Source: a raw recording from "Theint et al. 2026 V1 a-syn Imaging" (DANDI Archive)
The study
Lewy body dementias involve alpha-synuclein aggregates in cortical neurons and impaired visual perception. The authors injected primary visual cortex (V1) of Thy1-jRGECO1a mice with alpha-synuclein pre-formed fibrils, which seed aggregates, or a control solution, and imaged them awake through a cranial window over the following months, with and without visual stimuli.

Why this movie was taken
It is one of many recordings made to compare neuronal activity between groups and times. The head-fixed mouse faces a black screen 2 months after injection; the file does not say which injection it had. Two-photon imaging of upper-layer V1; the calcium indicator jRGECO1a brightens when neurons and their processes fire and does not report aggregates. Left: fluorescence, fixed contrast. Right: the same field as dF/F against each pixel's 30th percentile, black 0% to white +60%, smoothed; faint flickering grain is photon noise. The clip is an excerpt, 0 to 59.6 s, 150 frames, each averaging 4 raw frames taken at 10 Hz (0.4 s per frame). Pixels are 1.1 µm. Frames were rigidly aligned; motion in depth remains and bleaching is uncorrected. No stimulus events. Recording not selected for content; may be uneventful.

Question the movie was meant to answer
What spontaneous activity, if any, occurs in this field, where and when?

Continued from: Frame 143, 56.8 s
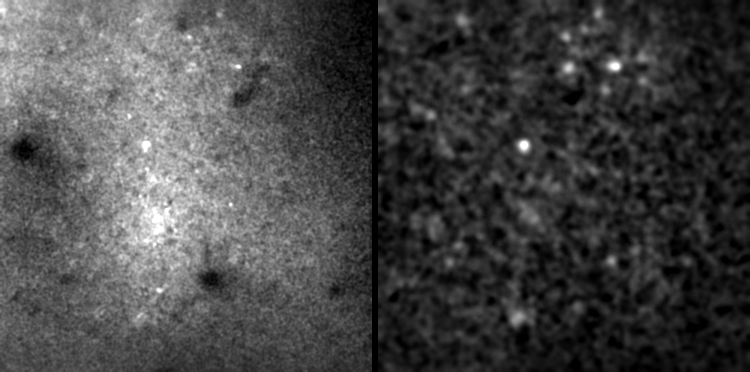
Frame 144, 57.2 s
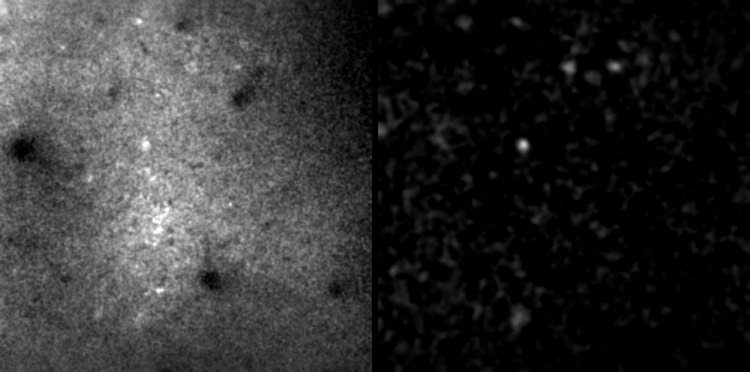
The two strongly active neurons are probably clearing calcium after their bursts as the shared drive around them ends. The cell between the left and upper vessels falls below the +60% limit but stays the clearest source in the field. The one just above the upper vessel halves, perhaps because it fired fewer spikes. Both outlast the neuropil, which drops by about 11% within 0.4 s to just below baseline in all parts of the field. Since the indicator itself decays faster than this interval, their persistence suggests a few spikes after the burst.

The weaker cell to the left of the second source dims less and now nearly matches it, suggesting further spikes there too. The low cell is reduced to a faint patch, and the weaker spots at the top edge are mostly lost.

The fine pattern of vessels and cells is as close to the preceding frame as at almost any moment of the clip, so the fall is very probably the end of pooled activity and not a change of depth.

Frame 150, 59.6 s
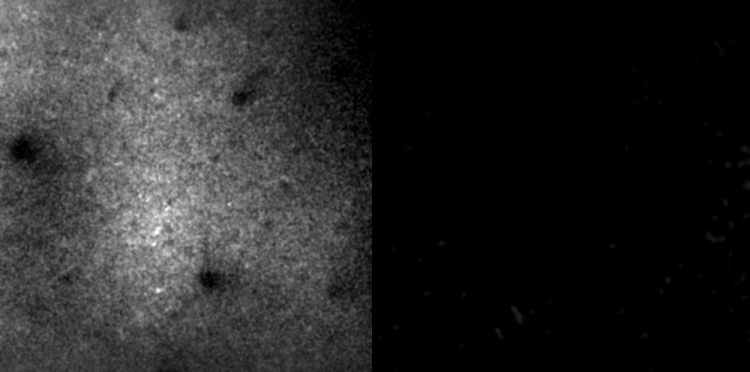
The network ends with a second deep lull, a weak recovery and another decline. Neuropil falls to 14 and 17% below baseline at 57.6 and 58.0 s in every part of the field, is back at baseline at 58.4 and 58.8 s, then sinks again to about 11% below by 59.6 s. Alternating silence and return of shared input to axons and dendrites would do this, with arousal or movement as possible drivers. Fixed structures lose a little more contrast here than in earlier lulls, so a small displacement probably contributes.

The cell between the left and upper vessels disappears and returns with its surroundings, at the same spot, and so does the weaker cell left of the source above the upper vessel. Both may have fired again when drive returned, though partial refocusing remains possible. The source just above the upper vessel returns only faintly. An upper-left cell also brightens at 58.8 s.

A low-left cell brightens at 59.2 s as the field dims and is gone by 59.6 s, the best candidate for firing independent of the shared swing. Across the clip, spontaneous activity appears as sparse, rotating single-cell bursts over a neuropil that rises and falls together across the whole field.

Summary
Thy1-driven jRGECO1a reports calcium entering V1 pyramidal neurons as they spike; in such mice its signal halves in 0.11 to 0.18 s (anesthetized V1; PMC6181368). Two layers of activity appear. Single cells or small groups brightened in turn, mostly for one or two frames: a neuron left of center at 16.8 to 17.2 s, a low-left soma (21.2 to 22.4 s), a pair beside the left vessel (35.2 s), a central neuron with two low-left neighbors (44.0 to 45.6 s), two touching central cells (48.0 to 50.8 s) and two neurons at 53.6 s. The source that saturated at 0.0 s rose again at 4.4, 45.2, 48.0 and 50.8 s. Beneath them the neuropil rose and fell together across the whole field, up to about 15% above baseline (13.2, 18.8, 34.4, 45.2, 53.2, 56.8 s) and 9 to 17% below (19.2, 28.8, 38.8 to 39.2, 42.8, 46.4, 55.2 to 56.0, 57.6 to 58.0, 59.6 s). Fixed bright structures kept nearly all their contrast in these lulls, so most of the dimming is probably a real pause in pooled activity of axons and dendrites.

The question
The movie answers it in part. Spontaneous activity occurs as sparse cell transients spread over the left, center, top edge and lower field, with fewer toward the dimmer far right. The safest far exceed their surroundings: 16.8 to 17.2, 37.2, 44.8, 50.8 and 53.6 s. Field-wide neuropil swings occur every few seconds, often changing by more than 10% within 0.4 s, and more cells are up when the neuropil is high. The strongest shared moment is 34.4 s; most somata still do not join. The plane drifts slowly, most around 34 to 38 s and again from about 52 s, so the many extra sources near 38 s are uncertain, and small movements probably add to the last lulls. Spike rates cannot be read, and one recording of unknown injection cannot compare groups.

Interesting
1. The neuropil swings are shared by all four quarters of the field, and swings of similar size occur in another spontaneous recording and a grating recording of this mouse and in two other mice, so they are not peculiar to this clip. Neuropil calcium in layer 2/3 follows the local field potential in anesthetized mice (PMC9950142). They may reflect changing common input or arousal. I am moderately confident that they are neural. Blood absorption is probably too small: it changed a calcium-independent label by about 1% on average at running onset (PMC12119086). Test with such a label, pupil and movement video, and field potentials.

2. Adjacent cells fired together or in alternation (35.2, 44.0 to 45.2, 48.0 to 50.8 s). Shared input is likelier than one cell driving the other, because firing a single V1 pyramidal cell recruited under 1% of its neighbors (PMC5911487). Confidence is low; chance remains possible. Test with longer recordings and shuffled timing.

3. A few cells stayed bright for about a second, much longer than the indicator's decay (4.8 to 5.6, 21.2 to 22.4 s), so they probably kept spiking. Confidence is moderate. Test with faster imaging or cell-attached recording.

